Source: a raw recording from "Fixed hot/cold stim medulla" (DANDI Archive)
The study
The authors image calcium by two-photon microscopy in live larval zebrafish while the water flowing past them is warmed and cooled, and ask how medulla neurons represent hot and cold. Planes were recorded one after another, each during its own run of the same sequence.

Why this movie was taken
It is one of many plane recordings, not chosen for what it shows, and may be uneventful. The larva is 5 days old, nac -/-, Elavl3-H2B:GCaMP6s; each small spot is a neuronal nucleus, brighter when its neuron is active. One grey panel, aimed at the medulla; neighbouring regions may be included. 171 frames, 0-1068 s, each a 6.3 s average, so faster changes are blurred; 0.893 µm pixels. Approximate temperatures: 25 °C at start; cooling 28-81 s to 19; warming 81-107 s to 25 and 138-163 s to 30; slight cooling, then warming 198-227 s to 33; about 32 until 318 s; cooling to 19 by 418 s; warming 501-549 s to 25 and 628-665 s to 31; cooling 737-813 s to 25.5 and 871-927 s to 19; warming 973-1010 s to 28; cooling 1024-1054 s to 25; warming to 28 at the end. Fixed contrast, 0.8 px smoothing; no motion or bleaching correction. Speckle is photon noise; focus may drift; the picture may be rotated or mirrored.

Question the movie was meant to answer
Does the activity of neurons in this plane change with water temperature, and if so, where and when?

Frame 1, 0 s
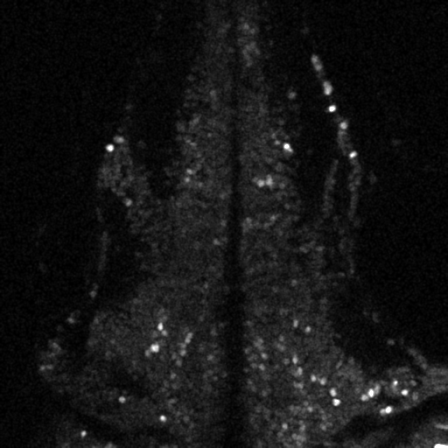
This is the hindbrain of a live larva, its two halves separated by a dark, nucleus-poor midline. It probably tapers toward the spinal cord at the narrow end and broadens toward the anterior hindbrain, with clusters outside the brain that may be cranial sensory ganglia. The two sides do not match, so the plane is probably tilted.

In larval zebrafish, other work shows that temperature is sensed by trigeminal and other somatosensory neurons, whose signals reach hindbrain circuits that transform them and adjust swimming. Calcium entering during spiking reaches the nucleus, where H2B:GCaMP6s brightens; the slow sensor and 6.3 s averaging report sustained activity rather than single spikes. The experiment will ask whether medullary neurons follow absolute temperature, its direction or rate of change, or neither, and whether heating and cooling recruit different cells.

At about 25 °C, before the first cooling, most nuclei are dim. A sparse set is bright: small groups on both sides of the anterior hindbrain, a few more posterior cells, and a chain and cluster outside the brain. These may be spontaneously or tonically active, but one frame cannot separate that from high reporter expression or autofluorescence, so this is only the baseline; no thermal response can be read yet.

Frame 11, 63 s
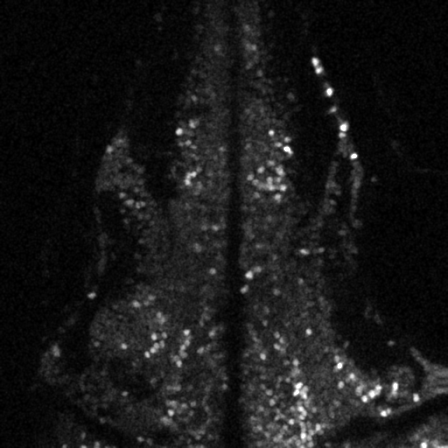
Cooling is accompanied by the recruitment of selected hindbrain neurons on both sides. The frame-to-frame pattern was fairly stable from 13 s until cooling began at 28 s. Nuclei beside the midline in the mid-hindbrain then brightened by about 44 s, and the paired lateral groups toward the spinal cord gained active members through 63 s, more on one side. A dense anterior group on that same side climbed steadily from about 31-38 s and is nearly twice as bright by 63 s, while a lateral mid-hindbrain pair, dark until then, appeared at about 50 s.

The build-up suggests sustained excitatory drive, probably from cold-sensitive somatosensory afferents. Falling temperature and lower temperature cannot yet be separated, and swimming or arousal could also contribute. Neighbouring nuclei stayed dim, which argues against a general sensor effect.

Not every cell follows: one nucleus at the anterior lateral edge peaked around 31-44 s and then dimmed, part of the opposite anterior group weakened, and the chain outside the brain stayed bright throughout. Differences between 0 and 13 s preceded cooling and probably include a focus shift.

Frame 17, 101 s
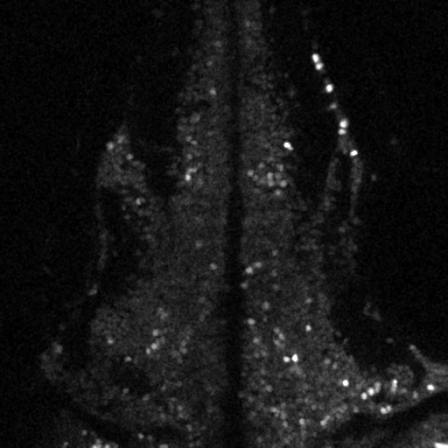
Most cold-recruited hindbrain neurons are switching off as the water rewarms, while a few other neurons turn on. The posterior lateral groups and the anterior group on the sparser side held their activity to about 82 s, then faded by 94-101 s. The lateral mid-hindbrain pair peaked at 75-82 s, just as cooling ended, and was almost gone by 94 s; the midline nuclei declined more slowly. The dense anterior group weakened earlier, between 75 and 82 s, so its drive probably adapts or depends on cooling rate.

Much activity was lost before the water regained 25 °C, and sensor decay can only delay such a fall, so falling temperature or withdrawal of drive by warming fits better than absolute cold alone. By 94 s, a medial anterior nucleus and one nearer the lateral edge had brightened, a neighbour of the first joining by 101 s. These are candidate warming-responsive cells, though one trial cannot exclude swimming.

The brain also slid about 3 µm along the body axis between 75 and 101 s, so some nuclei may have left or entered the plane, which weakens the new candidates most. The chain outside the brain and one posterior lateral nucleus remain bright, so the loss is selective.

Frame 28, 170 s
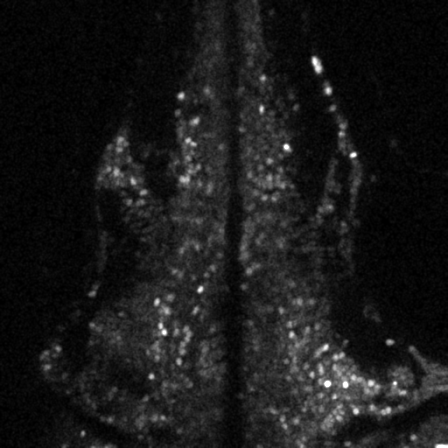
Many hindbrain neurons switch on together on both sides just after warming to 30 °C has ended. At steady 25 °C activity was sparse: anterior lateral cells turned on and off, and a posterior lateral group partly regained activity without a temperature change. Warming from 138 s recruited little, and even at 163 s, as the ramp finished, most groups were still quiet. By 170 s the posterior lateral groups, paired anterior columns, dense anterior lateral group and nuclei in the cluster beside the posterior hindbrain had all brightened within one frame.

The delay suggests drive that accumulates or must pass a heat threshold, probably from heat-sensitive afferents, rather than simple tracking of warming rate. Because activity occupies territories also used during cooling, it could instead reflect shared arousal or swimming. The brain also slid by 2-3 µm during the ramp and back again, altering the chain and blurring the narrow end, so some changes may be focus, though such widespread brightening in one frame argues for real activity.

The earlier medial anterior pair faded by 113 s and did not clearly return, weakening its case as warming-responsive.

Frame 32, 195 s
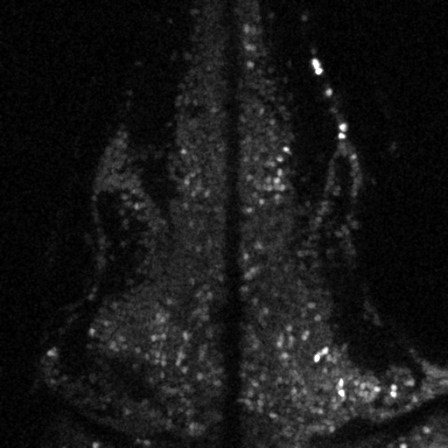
The broad activation seen just after warming is fading, although the water stays near 30 °C and cools only slightly. Between 170 and 182 s, the cluster beside the posterior hindbrain, the sparser-side posterior group and anterior columns, and most of the dense anterior lateral group dim. Such a brief burst fits adapting heat drive or a short bout of arousal or swimming better than sustained coding of absolute temperature.

The loss is uneven: posterior lateral neurons on the denser side remain active, and a pair at the edge of the anterior group stays bright, or strengthens, through 195 s. That pair was already bright at 157 s, before the burst, and also at 126-138 s in steady 25 °C water, so it is an intermittently active pair rather than a sustained heat response.

However, the tissue is also moving through focus. The chain and the tissue loop beside the brain change form, and different nuclei appear near the spinal cord by 188 s, so these need not be newly recruited. The same movement weakens my earlier reading: part of the synchronous brightening at 170 s could be a change of plane. From 188 to 195 s the pattern is nearly stable.

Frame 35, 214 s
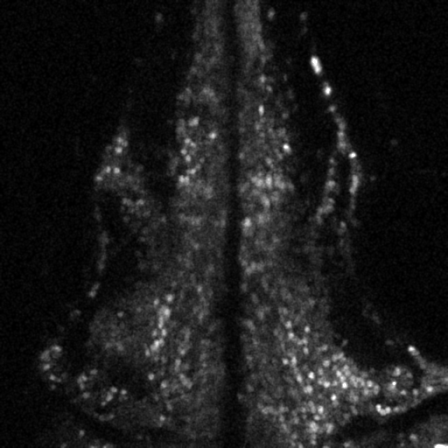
Many hindbrain neurons appear to switch on again as the water warms from about 29 toward 33 °C. Little is recruited by 201 s, but by 207 s the anterior columns and both posterior lateral groups brighten. By 214 s more nuclei in these groups and in the cluster beside the posterior hindbrain stand out, with many separate nuclei bright in the dense anterior group. This starts within about 9 s of warming, against some 30 s in the previous ramp, yet both times the water was close to 30 °C. That fits a heat threshold, though arousal or swimming triggered by heat could do the same.

The tissue has moved through focus too: nuclei near the spinal cord vanish, the chain outside the brain blurs and the loop below it narrows, while the brain slides nearly 2 µm along the body axis. A similar slide came with each earlier warming, so warming itself, rather than swimming alone, may displace the brain and bring other nuclei into view.

The bright anterior pair fades by 207-214 s as the water gets hotter, a further reason not to count it as heat-driven, unless it left the plane.

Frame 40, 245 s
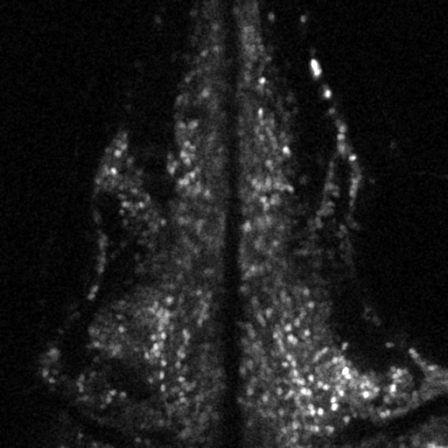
Many hindbrain neurons stay active through the end of warming at 227 s and for about 18 s at roughly 32 °C, so the drive no longer looks like a brief burst. The dense anterior lateral group and the posterior lateral groups on both sides remain bright to 245 s. By 226 s more anterior nuclei stand out on both sides. Although the nuclear sensor decays slowly, this outlasts the fading seen within 12 s after 170 s, and fits sustained drive at higher heat, perhaps above a threshold. Repeated swimming or arousal could also maintain it.

Individual cells differ: a short row at the edge of the anterior lateral cluster is bright through 226 s and then fades, whereas nuclei deeper in the dense group are still bright or stronger at 245 s. These may be adapting and sustained populations.

A cell outside the brain is bright only from 226 to 239 s, as nearby tissue changes form, so focus probably contributes there and to the abrupt 226 s brightening.

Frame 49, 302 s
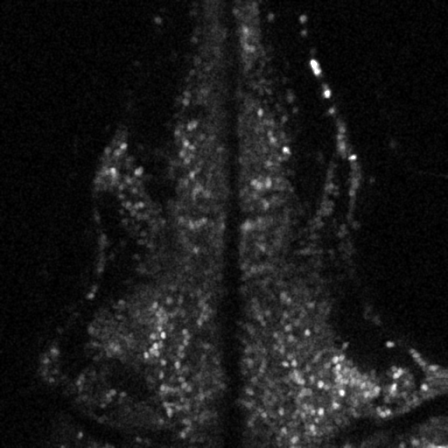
Many hindbrain neurons recruited by heating lose activity while the water stays near 32 °C, but they decline in pulses rather than smoothly. The posterior lateral groups on both sides, a medial anterior band, mid-hindbrain nuclei flanking the midline and tissue toward the spinal cord peak together at about 251, 270, 283 and 295 s and dip between, the last dip at 302 s. With no temperature step to pace them, these are probably recurring bursts of swimming, arousal or ongoing network activity. The brain barely shifts within the picture from dip to peak and the chain outside it stays bright, so sideways movement does not explain them.

Beneath the pulses the activity sinks, so the drive probably adapts or depends partly on recent warming. The anterior neurons on the denser side are strongly active through 264-276 s, but the medial part of that group is clearly weaker by 283-302 s, and the posterior lateral groups keep fewer bright nuclei.

The lateral edge of the dense group weakens at 264-276 s and brightens again by 283 s, in step with one of the shared peaks. The mid-hindbrain nuclei facing each other across the midline are active throughout, already bright at 245-251 s, so they are not late recruits.

The sustained drive I proposed at 245 s therefore holds for only a subset, and the deeper nuclei are not uniformly sustained.

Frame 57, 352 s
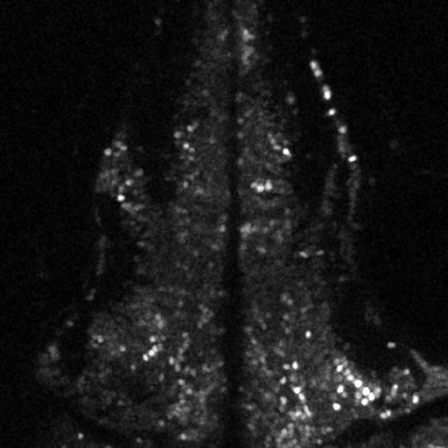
Cooling from about 32 °C, which began at 318 s, is replacing the remnants of the heat response with activity in a smaller, sharper set of neurons. Between 320 and 333 s the anterior hindbrain quiets overall, much of the medial dense group dimming. The lateral mid-hindbrain pair instead starts to brighten by about 333 s, 15 s into cooling and with the water still near 30 °C, and climbs steadily to 352 s. A row along the lateral edge of the dense group and a posterior trio also stand out at 352 s, and a nucleus beside the dense group's outer edge has switched on.

If the ramp is steady, the water is still near 28 °C, warmer than at the start, so falling temperature explains this recruitment better than absolute cold. The first cooling engaged the same pair and similar dense anterior territory, which strengthens that reading; the midline nuclei that answered it do not reappear here.

At 346 s a burst interrupts the change: both posterior groups, the medial anterior band, mid-hindbrain nuclei flanking the midline and the cluster beside the posterior hindbrain brighten together and most fall back by 352 s. Such a brief, general event fits swimming or arousal rather than cold. The loop outside the brain also dims, so slight focus drift may contribute.

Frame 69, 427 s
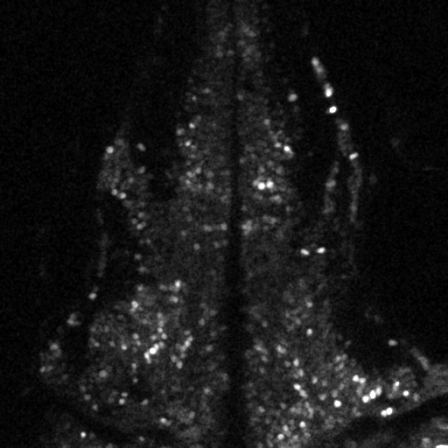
The long cooling is recruiting hindbrain neurons in sequence rather than all at once. Along the edge of the dense anterior group, much of the row that lit early fades by 364-377 s, leaving a cluster at its anterior-lateral end that thins from about 402 s, although cooling continues until 418 s. These cells probably adapt or respond to the onset of cooling. Medial anterior neurons on that side strengthen around 377-402 s, then weaken by 427 s. On the sparser side, anterior neurons join from about 390-402 s, when steady cooling would put the water near 21-23 °C, and remain active at 427 s, after it has reached 19 °C, as do nuclei flanking the midline.

The lateral mid-hindbrain pair behaves most simply: it doubles in brightness through the ramp, peaks at 402-408 s and is already falling at 427 s, 9 s after cooling ends. Its peak just before the ramp stops fits drive that accumulates while temperature falls.

My falling-temperature explanation at 352 s therefore fits this pair and the early cells; later ones may need a colder threshold or accumulated drive. A tissue shift between 390 and 402 s, which dims nuclei toward the spinal cord, could exaggerate this late recruitment, and 9 s of steady cold is too short to prove persistence.

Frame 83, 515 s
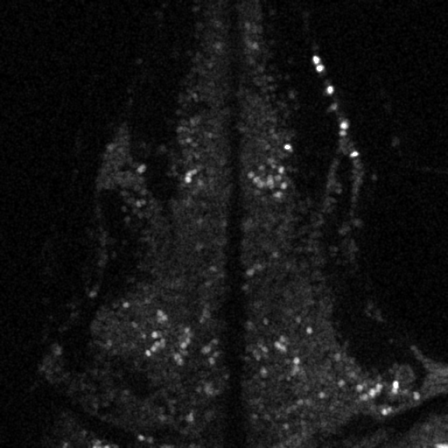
Holding the water at 19 °C separates transient from sustained cold activity. Much of the dense anterior group, the mid-hindbrain pair and the nuclei flanking the midline fade between 427 and 459 s, so their drive probably adapts once cooling stops.

Small medial anterior clusters on both sides, and part of the dense group's lateral edge, stay active to 503 s. In the posterior lateral group on the denser side, two bright nuclei give way to a compact cluster by 459-471 s, still active at 515 s. More than 80 s of steady cold outlasts plausible sensor decay, so these cells may report absolute cold, though tonic firing or high reporter expression could contribute. Changes in the chain and loop outside the brain indicate a focus shift, which may exaggerate both losses and gains.

By 515 s, 14 s into warming, the anterior clusters weaken modestly, while a few nuclei nearer the midline on the sparser side strengthen from about 503 s. These are tentative warming-responsive cells.

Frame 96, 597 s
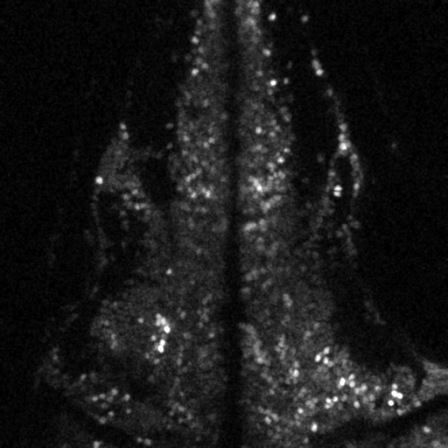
Hindbrain neurons switch on together while the water is steady near 25 °C, so this broad activation needs neither heat nor an ongoing temperature change. Between 591 and 597 s, nuclei brighten in both posterior lateral groups, along the edges toward the spinal cord, and in anterior groups on both sides. This comes about 48 s after warming ended and resembles the 170 s burst, so my heat-threshold explanation there is weakened: a swimming bout or arousal probably drives such events, though heat may make them likelier. The chain and loop outside the brain also change form, so movement probably brings some different nuclei into focus.

Before this, much of the cold-sustained activity disappeared as the water warmed. The compact posterior cluster and sparser-side anterior cells faded through 528-553 s. The brain slid along the body axis during this ramp and changed plane, which may exaggerate the loss. But it had slid back by 565-584 s and the posterior groups were still dimmer than in the cold, so withdrawal of cold drive probably contributes.

The tentative warming cells near the midline also faded, weakening that label. On the denser side, a lateral anterior pair brightened by 540-553 s, late in warming, then became intermittent, so it is not clearly temperature-locked.

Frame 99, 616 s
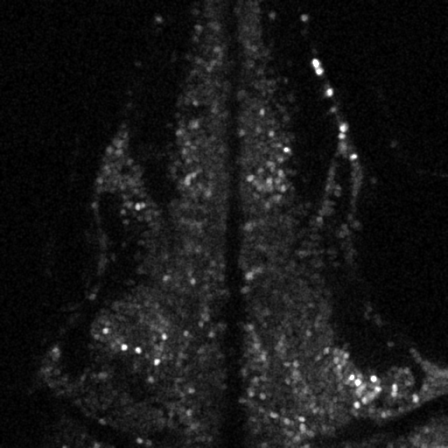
The hindbrain-wide activation peaks and then collapses while the water stays near 25 °C, so the whole episode ran its course without a thermal cue. At 603 s more neurons join, notably a dense medial anterior band beside the midline on the denser side, mid-hindbrain nuclei and the posterior groups. By 609 s most have dimmed, and by 616 s the tissue toward the spinal cord is quiet. This rise and fall resembles the burst at 170-182 s and fits a bout of swimming or arousal, although no behaviour is shown.

Nuclear GCaMP6s is reported to decay in about 4 s (PMC8154985), so a signal that roughly halves from frame to frame is what neurons that have stopped firing would give. The brain also seems to return to its earlier plane, since the chain outside it sharpens and a bright pair in its loop disappears; that pair may instead be active sensory neurons falling silent.

The loss is selective, however. Neurons at the lateral edge of the dense anterior group remain strongly bright, and a few scattered anterior nuclei stand out on the sparser side, suggesting ongoing activity unrelated to a temperature step.

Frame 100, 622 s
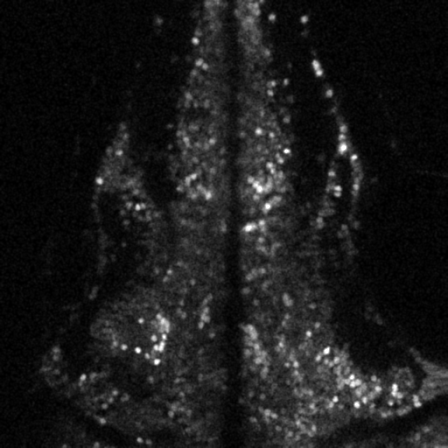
Hindbrain neurons switch on together again, about 20 s after the previous peak and just before warming is due at 628 s. Within one frame, activity rises in both posterior lateral groups, along the edges toward the spinal cord, in a cluster on the sparser side of the anterior hindbrain, in the medial anterior band beside the midline, and across the dense anterior lateral group. My statement at 616 s that the episode had run its course was premature: it was a lull between bursts.

The pair in the loop outside the brain returns and the chain blurs, as in the earlier burst, so activation and tissue displacement recur together. Repeated swimming attempts would explain both, probably with motor-related or arousal neurons firing as the brain shifts, but the same shift must also bring different nuclei into view. A lateral nucleus on the sparser side disappears, consistent with this. Because the recruitment precedes the scheduled warming, any heat response in the coming ramp will start from an already active network.

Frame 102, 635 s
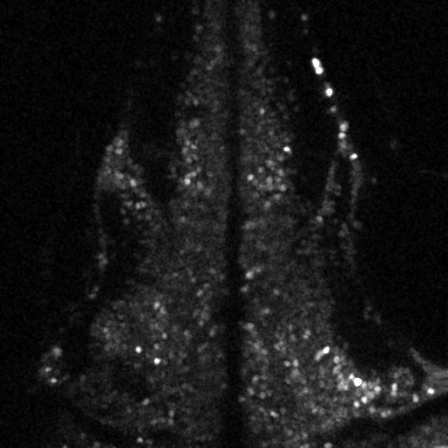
The second hindbrain-wide burst ends as warming begins, so the first seconds of warming neither sustain the network nor recruit it broadly. Activity lasts to 628 s, when nuclei in the cluster beside the posterior hindbrain brighten while those toward the spinal cord begin to fade. By 635 s, about 7 s into the ramp, the medial anterior band, the bright nuclei beside the midline and much of both posterior lateral groups have dimmed.

A swimming or arousal bout ending fits best, and the fall is no faster than the sensor's reported decay allows. The chain outside the brain sharpens, the pair in its loop vanishes and nuclei return at the lateral margin of the sparser side, as after the 603 s peak, so the brain has probably also settled back into its earlier plane.

Neurons along the lateral edge of the dense anterior group stay active, one very strongly, and two sparser-side nuclei persist. Since they were bright before warming, they are not yet heat responders.

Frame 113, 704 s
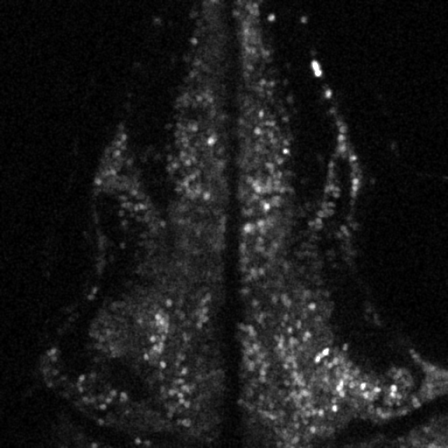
The set of active hindbrain neurons turns over gradually as the water warms, then a hindbrain-wide burst begins at steady heat. During the ramp and just after, the very bright edge nucleus of the dense anterior group dims by 660 s while a medial row there strengthens by 660-666 s. Anterior columns on the sparser side gain members through 691 s. These are candidate heat-driven cells, whereas a mid-hindbrain group beside the midline fades by 678 s and may lose drive with warming, though it was not suppressed at 302 s. The brain slid about 2 µm along the body axis and back between 641 and 679 s, as in earlier ramps, so part of this turnover may be a change of plane.

By 704 s, some 39 s after warming ended near 31 °C, both posterior lateral groups, the medial anterior band, midline-flanking nuclei on the denser side and a sparser-side anterior lateral cluster brighten within about 13 s. This resembles the burst at steady 25 °C, so swimming or arousal is likely, perhaps made likelier by accumulated heat drive. The chain outside the brain dims and new nuclei appear toward the spinal cord, so displacement probably exaggerates the recruitment.

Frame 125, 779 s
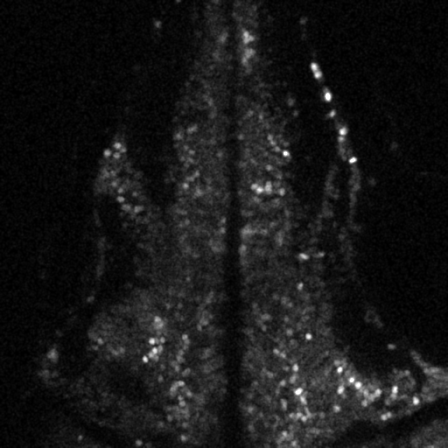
Cooling from about 31 °C, begun at 737 s, replaces broad hindbrain activity with a smaller, sharper set of neurons, much as it did at 346-352 s. The medial anterior band first fades by 716 s, then pulses at 748-754 and 767 s, together with the posterior groups. This happens during cooling, so these bursts do not require warming, but the water is still 29-31 °C and heat could still favour them. They again fit swimming or arousal. Elsewhere, activity stays broad until 766 s.

By 779 s, with the water near 28 °C, the band and much of both posterior lateral groups have dimmed. Active neurons remain along the dense group's lateral edge, in the opposite anterior group and in a posterior lateral row. The lateral mid-hindbrain pair lights up again from about 767-773 s, as it did in the two earlier coolings, and neurons near the spinal cord and at the tip of the cluster beside the posterior hindbrain have strengthened since about 754 s. This repeat supports falling-temperature drive, probably with loss of heat drive. However, the brain has slid about 2 µm along its axis since 704 s, the chain outside it sharpens and its loop dims, so a change of plane probably exaggerates the switch.

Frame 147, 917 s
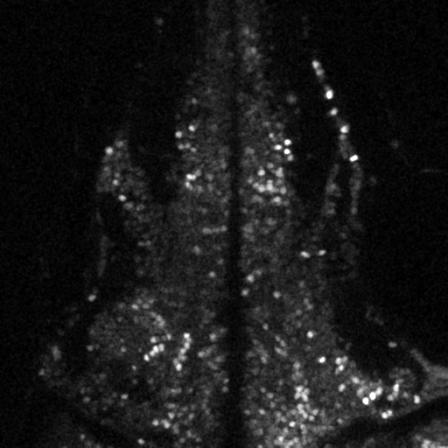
A second cooling step, from about 24.5 °C starting at 871 s, recruits hindbrain neurons on both sides after a quiet stretch, giving the clearest cold-linked rise so far. The mid-hindbrain pair stayed strongly active from 785 s until the first step ended at 813 s, then faded by 829-848 s as temperature levelled off; the posterior lateral groups were already dimming through that step. By 892 s, 21 s into renewed cooling, both posterior groups, nuclei beside the midline and the dense anterior group had brightened. By 917 s, near 20 °C if the ramp is steady, more had joined, including the medial anterior row on the sparser side.

The mid-hindbrain pair begins to rise again at about 892 s and is strong by 911-917 s. Having answered cooling at roughly 28 °C in the first step and at 20-22 °C in this one, and fallen silent between at 24-25 °C, it fits drive from falling temperature better than a fixed cold threshold.

The chain outside the brain keeps its form, so displacement explains less here than in the bursts, though neurons toward the spinal cord dim and slow drift remains possible. Swimming is not excluded, but this gradual build-up differs from the abrupt bursts.

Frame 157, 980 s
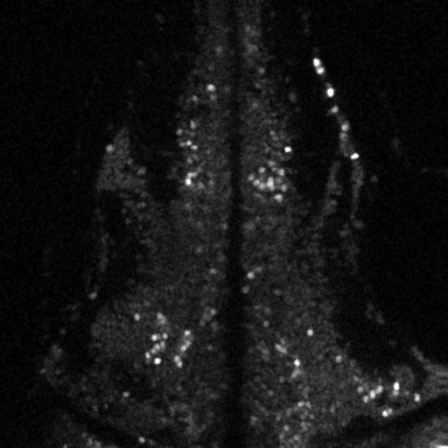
Holding the water at 19 °C again separates transient from sustained cold activity, much as at 427-515 s. The mid-hindbrain pair fades once cooling ends at 927 s and is gone by 949 s, and much of the dense anterior group dims progressively, so these cells probably need falling temperature or adapt quickly. Both posterior lateral groups, a cluster in the opposite anterior group and, more weakly, nuclei flanking the midline stay active to 967 s, 40 s into steady cold. They probably receive tonic cold drive. These midline nuclei are the ones recruited in the first cooling, not the flanking set that faded during the earlier hold.

A medial anterior nucleus on the denser side brightens strongly by 949 s with its neighbours, then weakens by 980 s, 7 s into warming. This could be late cold recruitment. However, the cluster beside the posterior hindbrain loses its bright nuclei over the same step, so a focus shift may contribute. A sparser-side medial row dims by 949 s and sharpens at 980 s, too early and too focus-sensitive to call a warming response.

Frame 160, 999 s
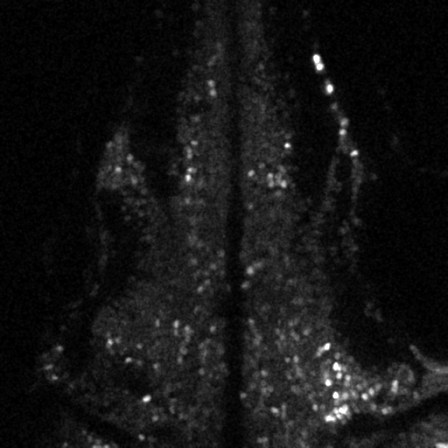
Warming from 19 °C shifts activity from cold-sustained hindbrain neurons to a different set. The posterior lateral groups and the anterior cluster on the sparser side begin to fade at 980-986 s, as warming starts, and have lost most of their cold activity by 993 s, 20 s into the ramp. This supports tonic cold drive, although a few posterior nuclei persist and those flanking the midline barely change.

Between 986 and 993 s, the medial part of the dense anterior group switches on strongly and stays bright at 999 s, while its most lateral cold-active nuclei weaken. With the water probably near 24-25 °C, rising temperature or release from cold-driven inhibition fits better than absolute heat. Individual nuclei also brighten on the sparser side and in the cluster beside the posterior hindbrain.

The brain slides almost 3 µm along the body axis between 980 and 999 s, and the chain and loop outside it change with it. A plane change may therefore account for much of this switch, and swimming remains possible. The sparser-side medial row I noted at 980 s fades, so it is not warming-responsive.

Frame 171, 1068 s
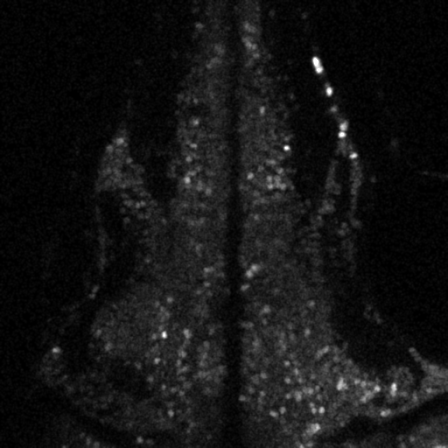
Hindbrain neurons go through a modest, partial activation as warming ends, then small sets turn over with the last cooling and rewarming. At 1005 s, in one frame, the cluster beside the posterior hindbrain brightens and falls back, and by 1011 s, near 28 °C, both posterior lateral groups are moderately brighter. The mid-hindbrain nuclei that lead the large bursts hardly respond, so this is weaker than those. The chain outside the brain dims at 1011 s, so a swimming bout with displacement may contribute. The dense group's strong activity at 999 s is mostly gone by 1018-1024 s, suggesting a transient response to rising temperature rather than warmth, unless those cells left the plane.

An edge pair strengthens before cooling begins at 1024 s, stays bright to 1043 s and fades by 1055 s, as intermittently as before. Cells farther lateral brighten by 1043 s and weaken by 1068 s with rewarming, fitting falling-temperature drive. The mid-hindbrain pair stays dark, however: this cooling, short and only to 25 °C, does not recruit it. A sparser-side anterior nucleus is bright at 1024-1030 s, faint through cooling and bright again at 1068 s. The brain slides back and forth by several micrometres over the same period, so this could be a warm cell or simply one leaving and re-entering the plane.

Temperature thus modulates selected neurons here, cooling most repeatably, but bursts and focus shifts confound heat responses.

